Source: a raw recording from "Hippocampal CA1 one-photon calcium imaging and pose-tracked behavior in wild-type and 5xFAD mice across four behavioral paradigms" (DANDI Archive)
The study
A collection of 201 sessions from 47 mice, made for asking how CA1 cells represent place, movement, objects and context across days, genotypes and treatments. Other recordings include 5xFAD mice and the drug MK-801; this mouse is wild type and no drug is stated.

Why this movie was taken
One routine recording of many, not chosen for its content. A 6-month-old male moves freely in a 44 x 44 cm arena with four fixed objects, day 2 of 4. GCaMP6s in dorsal CA1 (brighter when calcium rises in active neurons) is seen through a GRIN lens. Left: fluorescence. Right: local dF/F rise above each pixel's 30th percentile, diffuse background removed, black 0 to white +21.8%; field-wide changes show only on the left. The clip lasts 59.52 s and starts 93 s into the session; 169 frames, about 0.35 s apart, each averaging 7 raw frames; 2.12 µm pixels. Authors' motion correction; lossy compression; no bleaching correction. The animal is not shown. Scored: object 4 at 2.1-4.9 and 25.5-26.7 s, object 2 at 33.7-35.0 s, object 1 at 51.8-53.9 s; speed mostly 1-14 cm/s until 38 s, 0-3 cm/s at 38-58 s, then 7 cm/s.

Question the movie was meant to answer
Which CA1 cells change in calcium, when and where in the field, and does this relate to the mouse's position, movement or object visits?

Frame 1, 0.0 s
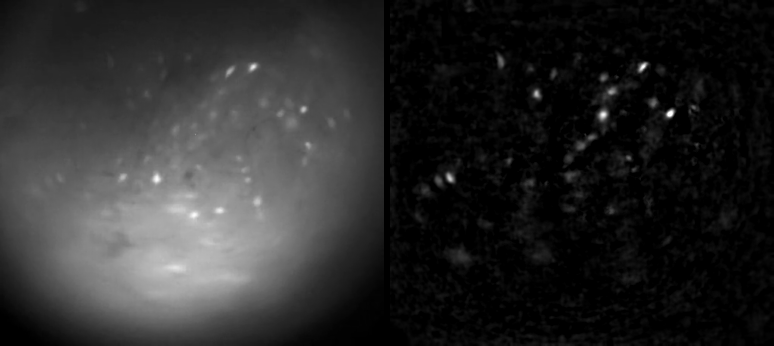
This is dorsal CA1 of a freely exploring mouse, where tightly packed neurons, probably mostly pyramidal cells, receive input from CA3 and entorhinal cortex while local interneurons restrain their firing. In other work, many CA1 pyramidal cells are place cells that fire in bursts when the animal crosses a particular spot, with speed, objects and context modulating them. Each burst opens voltage-gated calcium channels, and GCaMP6s reports the calcium rise. Because the indicator decays over a second or more, a bright soma may mark spikes that have already ended. The recording asks which cells join in as the mouse moves among four familiar-arena objects and then slows.

At the start, activity is sparse: about ten compact somata stand above their own baselines, including two strong ones toward the upper right of the field, one near its centre with a chain of weaker neighbours, and a small group at the far left. Most of the field is quiet. Resting brightness is a poor guide to activity, since several of the brightest somata in raw fluorescence show little dF/F rise, probably reflecting high indicator expression or steady calcium. The mouse is not yet at an object, with object 4 scored from 2.1 s, so these cells cannot be called object-responsive; position or movement could explain them, but one frame cannot tell.

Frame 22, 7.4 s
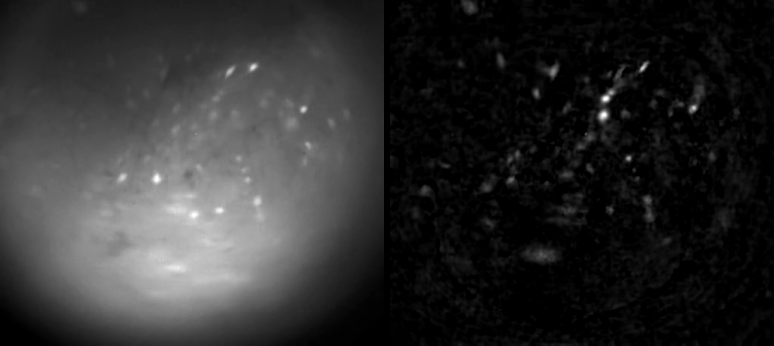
CA1 activity passes between small groups of cells rather than rising everywhere, as expected if different neurons burst as the mouse's position and behaviour change. The far-left group and the strong cell at the upper right fade over the first 2-3 s, a decline that fits calcium clearance plus slow GCaMP6s decay after their spikes have ended.

The central soma dims through the object 4 visit, is nearly silent at 5.0 s, then reappears by 6.4 s and is bright at 7.4 s together with its upper neighbour. The same two overlapped at about 0.7-2.5 s, so this is their second joint rise, which suggests shared input or neighbouring place preferences.

Three weaker signals come up late in the visit: one left of centre from about 3.9 s, one between it and the central chain at 4.6 s, and a second left soma at 5.0 s. Their onset near an object is a single coincidence and cannot establish object coding, and residual tissue motion could contribute.

A broad patch low in the field is raised by 1.4 s, before the visit, and persists; out-of-focus cells or neuropil probably produce it. From about 6 s, as the mouse speeds up to 11 cm/s, raw fluorescence also starts to climb across the whole field.

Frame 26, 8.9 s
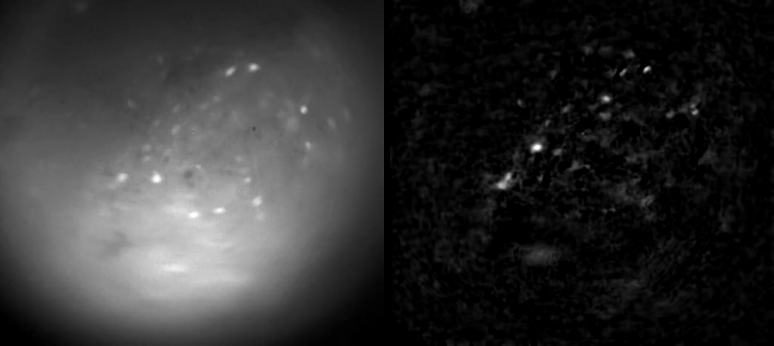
CA1 activity now passes from the central pair to cells farther left, as one small group's calcium clears while another probably starts to burst. The central soma falls steeply between 7.8 and 8.5 s, while its upper neighbour fades later and is still visible at 8.9 s. Their shared rise therefore did not mean identical firing, and the neighbour probably spiked longer or later.

Left of centre, one soma stays weak from 7.8 to 8.5 s, then brightens abruptly within about one sampled frame, which fits a fresh burst opening calcium channels. A second patch beyond it brightens in the same step. It lies beside a soma with high resting fluorescence, so a small tissue shift could contribute. Several cells also sharpen or change shape in the raw fluorescence, so focus may exaggerate the central soma's quick loss.

No object visit is scored here, so object contact does not explain this handover. A changing position or movement could, as could independent bursts; the sequence along the band does not show signal spreading from cell to cell.

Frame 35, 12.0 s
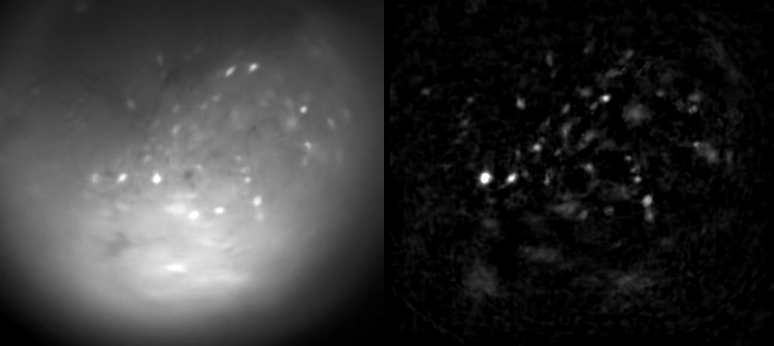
Another CA1 neuron, at the left end of the active band, fires strongly: its soma is silent at 8.9 s, faint at 9.2 s, at the top of the scale by 9.6 s and still there at 12.0 s. Holding that level for over 2 s suggests repeated spiking, although slow GCaMP6s decay and display saturation could hide a decline. In raw fluorescence it looks ring-like, as expected when cytosolic indicator surrounds a darker nucleus, which favours a real cell over tissue shift.

The soma that burst at 8.9 s stays high for about 2 s and loses its calcium only after 11 s, falling to near half by 12.0 s, so it too probably kept spiking. A neighbour touching it rises only briefly at 9.9 s. The patch noted earlier has condensed onto the brightly resting soma, so that cell is probably active, though a small shift remains possible.

The upper neighbour of the central soma, active at 7.4-8.9 s, fires again: it climbs from 10.6 s to a strong peak at 11.7 s, this time without the central soma. Other neurons right of centre rise weakly, with diffuse patches among them, suggesting broader but modest recruitment; focus change may contribute. No object visit is scored, so position or movement remains the likelier, untested, drive.

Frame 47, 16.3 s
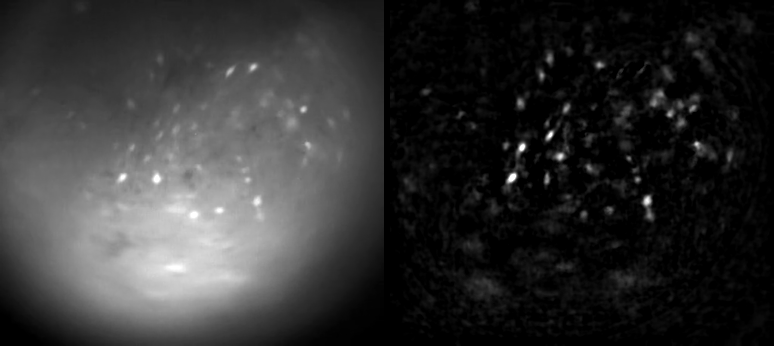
CA1 activity moves on again: the left-end neuron stops firing strongly and new cells are recruited. That soma is still bright at 12.8 s, clearly dimmer by 13.5 s and near baseline by 16.3 s. A fall over about 3 s fits calcium clearance and GCaMP6s decay, and its late start supports repeated spiking behind the earlier plateau. A far-left neuron beside it bursts within one sampled frame at 12.4 s and fades over about 2 s, as after a single burst.

The left-end cell's brightly resting neighbour stays high throughout, so it is either still firing or subject to a lasting shift or focus change. The soma just above that neighbour rises strongly by 13.8 s, falls to less than half by 15.2 s, then rises again between 15.2 and 15.6 s, so it probably fired two bursts. Two cells farther right rise with the second one. All three persist at 16.3 s, suggesting near-coincident bursts from shared input. However, several other cells jump in the same step, so focus may exaggerate the synchrony.

Diffuse patches right of centre fade by 15.6 s, probably out-of-focus cells or neuropil. No object visit is scored.

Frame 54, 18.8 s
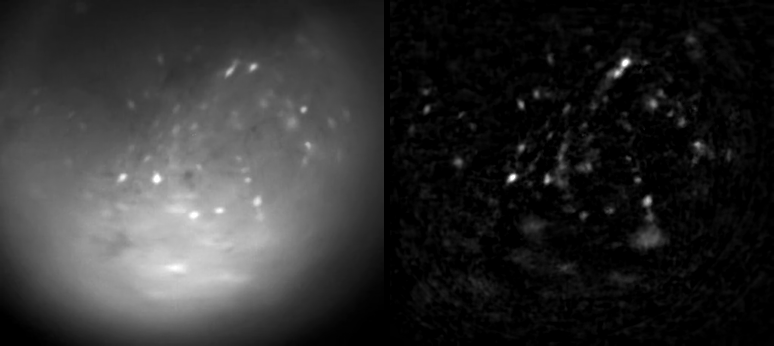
CA1 activity leaves the band of somata and appears in a new neuron at the upper right, with diffuse signal behind it. The three band cells bright at 16.3 s are clearly weaker by 18.1 s, fitting calcium clearance after their bursts. A cell in the right-hand cluster peaks at 17.0 s and then fades. It lies where the strong right-hand cell was at 0.0 s, so the same neuron has probably fired again.

Beside one of the two brightly resting upper-right somata, an elongated signal is faint at 17.7 s and strong from 18.1 s. That soma also lengthens in raw fluorescence while its partner changes little, so a fresh burst in it or in an overlapping cell is likelier than tissue shift alone. The rise comes as the mouse briefly crosses the arena centre, scored at 17.5-18.0 s, so position could drive it, but one crossing cannot show tuning.

A dim tail reaches back toward a hazy central strip already visible at 17.7 s. These could be dendrites or axons, or out-of-focus cells; the timing does not establish spread along one neuron. A diffuse patch below the lower-right pair also appears by 17.7 s, probably deeper cells or neuropil. No object visit is scored, and a focus change may exaggerate this handover.

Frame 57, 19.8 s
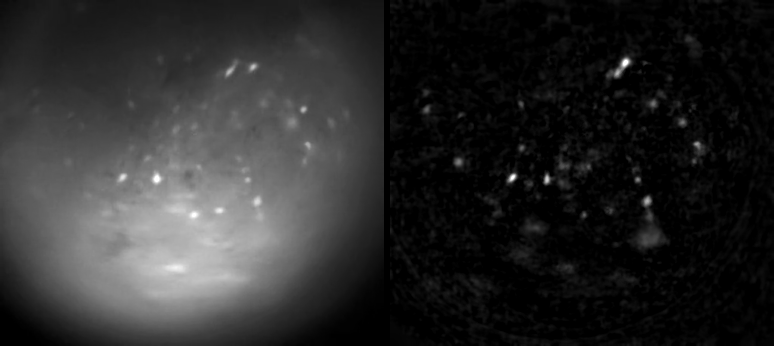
CA1 activity narrows to a few persistent neurons as the fine, widespread signal around them drops out. The upper-right neuron stays strong throughout, which fits continued spiking or slow GCaMP6s decay, and its short companion segment also remains. By contrast, the central strip fades steadily from about 18.1 s, and the longer tail holds to 19.1 s and then halves in one sampled frame, along with several small spots along the band. The strip's gradual loss fits calcium clearance in neuropil or out-of-focus cells, while the tail's abrupt one is faster than GCaMP6s usually decays and suggests a small focus or tissue shift. That weakens the earlier reading of the tail as an active dendrite or axon, although a brief neuropil signal remains possible.

Of the two brightly resting somata left of centre, the left stays high and the right is modestly stronger at 19.8 s, too small a change to call a new burst. The lower-right soma and the diffuse patch below it persist, so their signal outlasts this disturbance. No object visit is scored.

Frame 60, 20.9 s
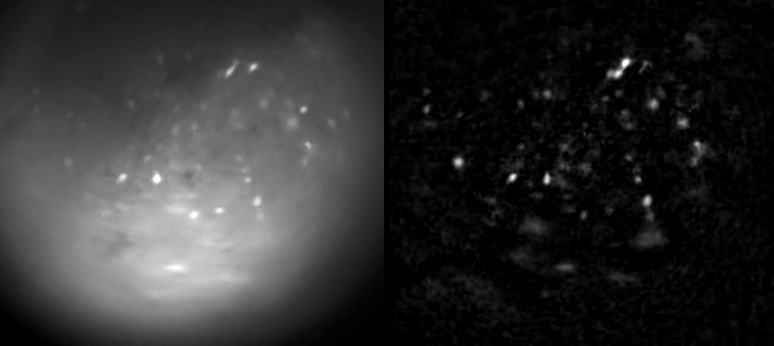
A CA1 neuron at the left edge of the active region, already weakly raised, probably fires a fresh burst. Its compact soma changes little at 20.2 s, brightens by 20.5 s and is strong at 20.9 s, while the two brightly resting somata to its right stay nearly steady. A rise this local fits calcium entry in one cell better than a shift of the whole tissue.

At the upper right, the companion segment beside the persistent neuron strengthens by 20.2 s and stays high. It may be a second, overlapping cell or part of the same one, and a small shift along that elongated soma could also contribute.

Several cells right of centre rise modestly, and fine central signal partly returns by 20.5-20.9 s. This could be weak recruitment with neuropil activity, or focus recovering after the earlier loss; sharpness in raw fluorescence changes too little to decide. No object visit is scored, so contact with an object does not explain the new burst.

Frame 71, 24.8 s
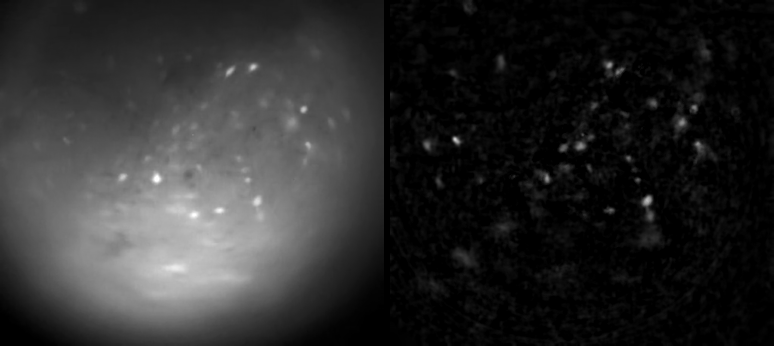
CA1 activity passes to new neurons while the earlier ones lose their calcium. The left-edge neuron weakens from 21.6 s and is nearly gone by 23.4 s, which fits clearance after one burst. Of the brightly resting pair, the left soma fades steadily and the right weakens only late.

At the upper right, the elongated soma and its companion decline as a compact spot beside them becomes strong by 22.0-22.3 s, holds to 23.4 s, then falls. Raw fluorescence shows it as a separate body while the two bright somata stay in place, so a neighbouring neuron probably burst.

A central haze, probably an out-of-focus cell or neuropil, peaks at 22.3-22.7 s. Above it, an elongated signal at 23.4 s gives way to one soma at 24.1 s and a second by 24.4 s; focus change may contribute. Another left-side neuron, above the earlier one, brightens within one sampled frame at 24.4 s. These rises precede the object 4 visit scored from 25.5 s by about 1 s, so contact did not trigger them, though approach might.

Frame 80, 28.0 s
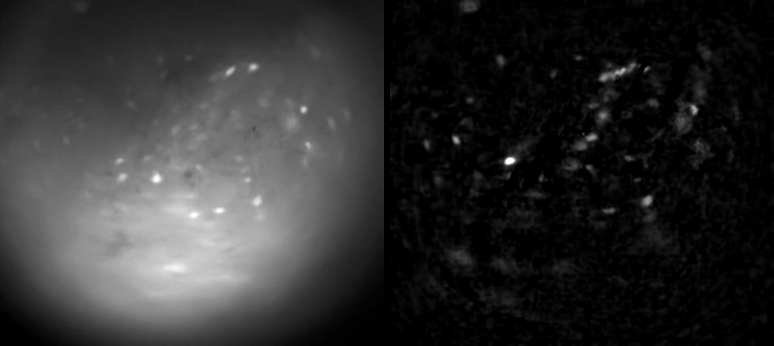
One CA1 neuron just above the left brightly resting soma fires a strong burst at about 28.0 s. Its soma is not distinguishable at 27.6 s and reaches the top of the scale one sampled frame later. A new compact body also appears in raw fluorescence, while the bright neighbours stay in place, so calcium entry is far likelier than a shift. The faint haze trailing from it could be a dendrite or scattered light.

During most of the object 4 visit no cell clearly bursts. The central pair and the left-side neuron instead lose signal by 26.2 s, as expected if their spiking had ended. A central soma does rise abruptly at 26.6 s, just as the visit ends. Two right-hand signals jump in the same frame, though, and other spots thin into arcs, so a tissue or focus shift is as likely as contact to explain it. The upper-right streaks that follow, beside a brightly resting soma, are also weak evidence of firing.

The left-side neuron is active again by 27.6 s, after the visit, so neither its second rise nor the new burst began during contact; departure or a new position might contribute.

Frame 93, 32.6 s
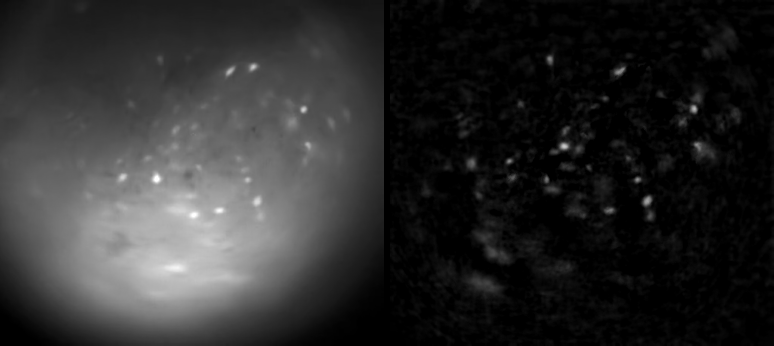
CA1 activity passes through successive neurons as the cell that burst at 28.0 s loses its calcium. That cell stays near the top of the scale to 29.8 s, then shrinks and dims to a faint spot by 32.6 s, a decline over about 3 s that fits the end of firing followed by clearance and slow GCaMP6s decay.

The central pair that was active together at 7-8 s fires again: its lower soma rises from 28.0 s to a modest peak at 29.1 s, and its upper neighbour becomes strong at 29.1 s and fades after 30.5 s. Their third overlap in this clip suggests shared input, though the upper cell also fired alone at 11.7 s. A far-left neuron then brightens between 30.5 and 31.2 s, at the same place as the one that burst at 12.4 s, with a diffuse tail and an elongated signal nearby. It fades within about 1.5 s, suggesting a brief burst; the tail could be a dendrite or scattered light. A central soma stands out at 32.6 s.

Around 30.5 s many somata sharpen and the upper-right streaks condense onto the elongated soma, which supports a focus or tissue shift. The lower-left haze at 32.6 s is probably out-of-focus signal. No object visit is scored, so these rises precede contact with object 2.

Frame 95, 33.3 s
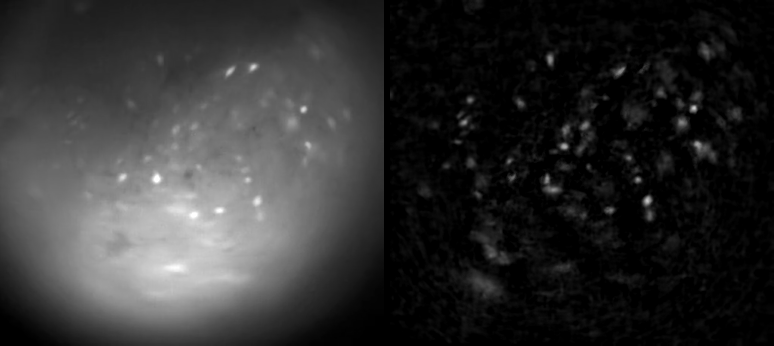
CA1 shows weak signal in many places just before the object 2 visit, with no single neuron firing a strong new burst. The central soma that stood out at 32.6 s holds through 32.9 s and dims by 33.3 s, while its upper-right neighbour strengthens. This could be a handover between nearby cells, as the first loses calcium and the second begins to spike.

At the far left, a small group of somata becomes distinct by 32.9 s and stays raised, while the soma below them fades. Hazy patches also spread among the upper-right cells, probably from out-of-focus neurons or neuropil.

So many modest changes could reflect shared input as the mouse approaches the object, but a focus or tissue shift is at least as likely: the right brightly resting soma gains a crescent along its lower edge rather than brightening as a whole. The lower-right pair stays active throughout. Contact is scored only from 33.7 s, so it cannot have started these changes.

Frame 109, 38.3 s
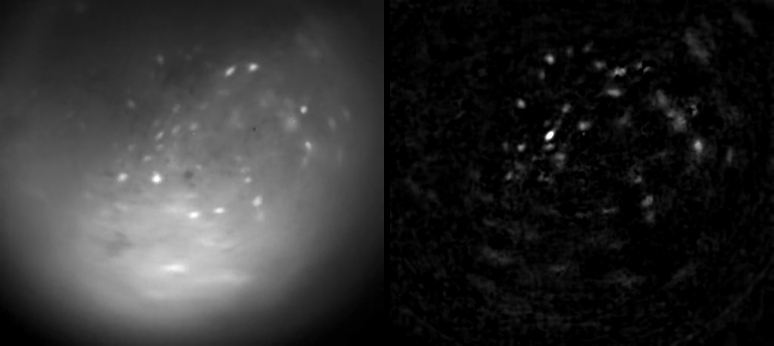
Two CA1 neurons fire strongly in turn, the first around the object 2 visit and the second after it. The upper-right elongated soma is moderately raised before contact, doubles at 34.0 s, peaks near 35.4 s, just after contact ends, and is still high at 36.5 s. Repeated spiking probably sustains it, but it also rose at 18-22 s and 30-32 s with no visit scored, so object 2 alone does not explain its firing.

The second neuron, in the central-left band, is silent at 35.1 s, bright at 35.8 s and still strong at 38.3 s, and a new body appears with it in raw fluorescence, favouring calcium entry. It sits at the same place as one of the band cells that fired at 15.6-18 s, so this is probably its second burst. Its onset falls within a centre crossing scored at 35.3-36.4 s, but the mouse was by the wall at 15.6 s, so arena centre is not its only trigger. A thin process links it to a smaller spot toward the upper right that also rose at 13-18 s. The process is probably a dendrite, although blur is possible; it dims before the soma, as thin processes often clear calcium faster.

From 37.2 s the elongated soma's signal breaks into fragments while the lower-right pair dims, so a tissue or focus shift probably adds to any real decay.

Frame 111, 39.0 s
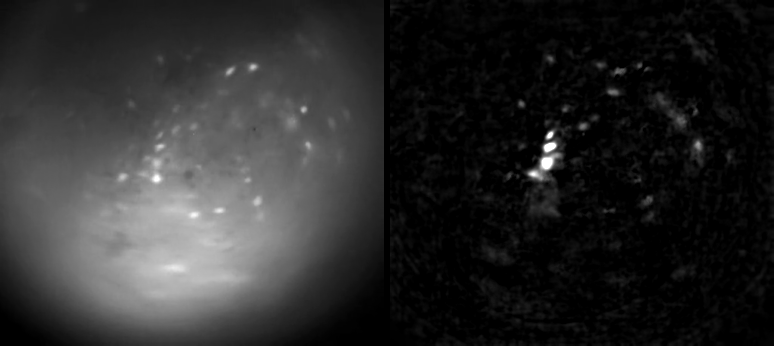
A tight cluster of neighbouring CA1 neurons bursts almost together, just below the soma that was already firing and as the mouse slows. The soma directly beneath it, only weakly raised at 38.3 s, becomes strong by 38.6 s along with a larger one below. A third signal, between the two brightly resting somata, also rises, and all three strengthen by 39.0 s. New bodies appear in raw fluorescence above the right brightly resting soma, which stays in place, so calcium entry is far likelier than a shift. The continued climb fits further spiking or GCaMP6s's slow rise.

Near-synchrony suggests shared input. In other work, CA1 cells fire together during sharp-wave ripples when mice pause, but they also do so outside ripples, locked to theta, in both running and immobility (PMC12517686). No field potential is shown here, so either is a guess. Scattered light may exaggerate the cells' overlap. The diffuse patch below rises with them and could be neuropil, dendrites or scatter, while its blunt edges may come from background removal.

At the same time raw fluorescence over the whole field falls by about 12% between 37.6 and 39.0 s as the mouse stops running. Local burst and field-wide signal therefore move in opposite directions, so the diffuse part, probably neuropil and out-of-focus cells or a blood-flow or focus effect, follows a different drive. No object visit is scored.

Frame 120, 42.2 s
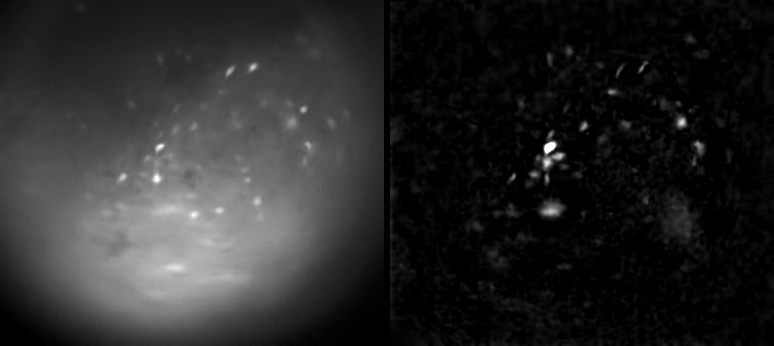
The burst in the tight CA1 cluster ends unevenly, with one neuron still strongly active while its neighbours lose calcium. The cell between the brightly resting pair goes first, clearly dimmer by 40.4 s. The original upper soma holds to about 40.7 s and is nearly gone by 42.2 s, while the large lower soma falls only partway, all fitting clearance after firing. The soma between the upper and lower ones stays at the top of the scale, so it probably kept spiking or began from a higher peak. Shared input may therefore have started these bursts without setting how long each lasted.

The diffuse patch below fades by 40.4 s while most of the cluster is still bright, so scatter from those somata is unlikely to be its main source. At 41.1 s a broad, blurred signal appears farther below in one sampled frame, together with jumps in many cells elsewhere and sharper raw fluorescence, while the far upper pair turns into thin streaks. A tissue or focus shift therefore probably brought it into view, and may add to the cluster's loss, though deeper cells or neuropil must supply its signal. The mouse is slow and no object visit is scored.

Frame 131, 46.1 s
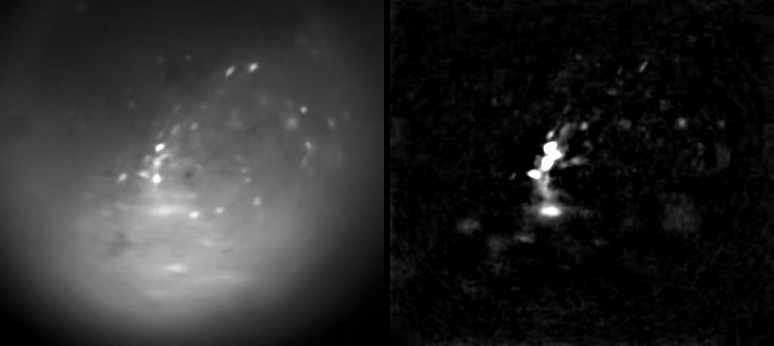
The same tight CA1 cluster fires again, more strongly than around 39 s, while the mouse is slow and away from objects. The persistent neuron stays at the top of the scale throughout, and the large lower soma is still partly raised from the first burst. A patch beside them strengthens at 44.6 s, and the upper soma, the one that fired from 35.8 s, brightens at 45.0-45.4 s. By 45.7-46.1 s the large lower soma, a cell beside it and the cell between the brightly resting pair reach the top of the scale, while the upper soma is already fading. Activity therefore peaks in sequence rather than all at once. The bodies stand out in raw fluorescence, and the brightly resting somata stay in place while distant cells hold steady or fade, so local calcium entry is far likelier than a shift.

Repeated co-activation within about 8 s strengthens the case for shared input or local coupling. Reactivation during a pause is possible, but untested without a field potential.

The blurred signal below climbs with the cluster from 45.4 s and jumps at 46.1 s, joined to it by a hazy column that brightens in raw fluorescence too. Dendrites, neuropil or deeper cells probably contribute, though scatter from such bright somata could too.

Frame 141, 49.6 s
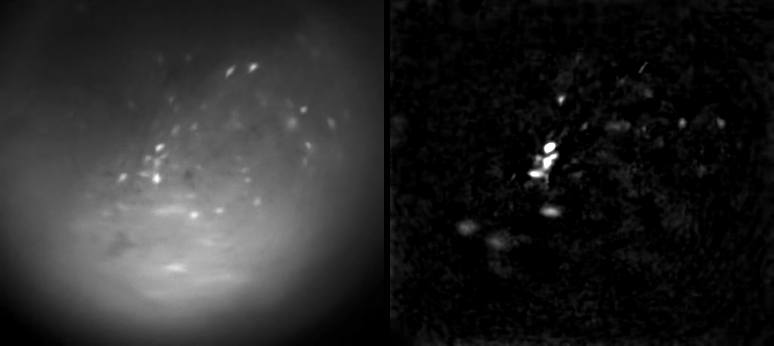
The tight CA1 cluster stops recruiting neighbours and slowly loses calcium, as expected when a shared burst ends and GCaMP6s decays. Its somata stay at or near the top of the scale, but their merged signal shrinks and separates into distinct bodies by 48.5 s. That points to a decline partly hidden by saturation, although some cells may still be spiking.

The hazy column below and the faint side branch fade sooner, mostly by 48.5 s. Thin processes or neuropil clearing calcium quickly could explain this, as could less scatter from dimming somata. The blurred signal farther down dims but outlasts the column, so it probably has a source of its own, perhaps deeper cells.

At 49.6 s a separate neuron above the cluster brightens abruptly while other cells stay in place, suggesting a fresh burst. Two diffuse lower-left patches strengthen at different times, near 46.8 and 49.6 s, probably from out-of-focus cells. The mouse remains slow, and object 1 contact is not scored until 51.8 s.

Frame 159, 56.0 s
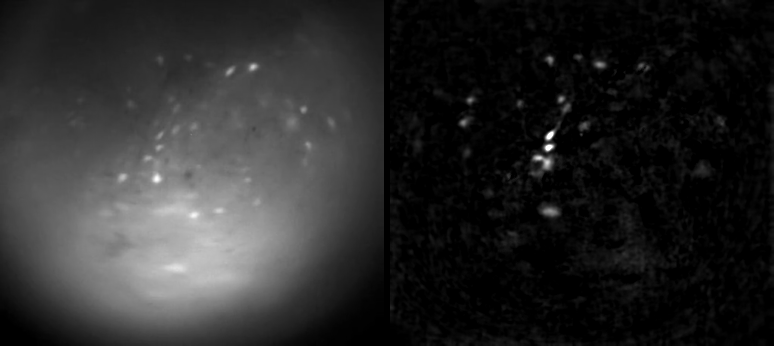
The upper soma of the tight CA1 cluster bursts again as the rest of the cluster loses calcium unevenly. It is not visible at 53.9 s but near the top of the scale by 54.9 s, and a new body appears with it in raw fluorescence, favouring calcium entry. It sits where the neuron that fired at 15.6, 35.8 and 45 s was, so this is probably the same cell bursting a fourth time. A thin process, probably a dendrite, again runs from it toward the upper right, as near 36-38 s.

In the cluster, the cell between the brightly resting pair fades first, clearly by 51.7 s, whereas the large lower soma holds to about 55.3 s and the persistent neuron beneath the upper soma begins to fall only near 55.6 s. Decay this slow suggests some continued spiking. Several distant signals drop together at 50.3 s and the field blurs, so a focus change adds to the first loss.

No clear burst begins during the object 1 visit, and the upper soma fires only after it, so departure or position may matter more than contact. The blurred signal below dims, then brightens at 54.2 s while no cluster cell rises, supporting a separate source. Several scattered somata stand out by 56.0 s, and some sharpen in raw fluorescence, so focus may contribute to this apparent recruitment.

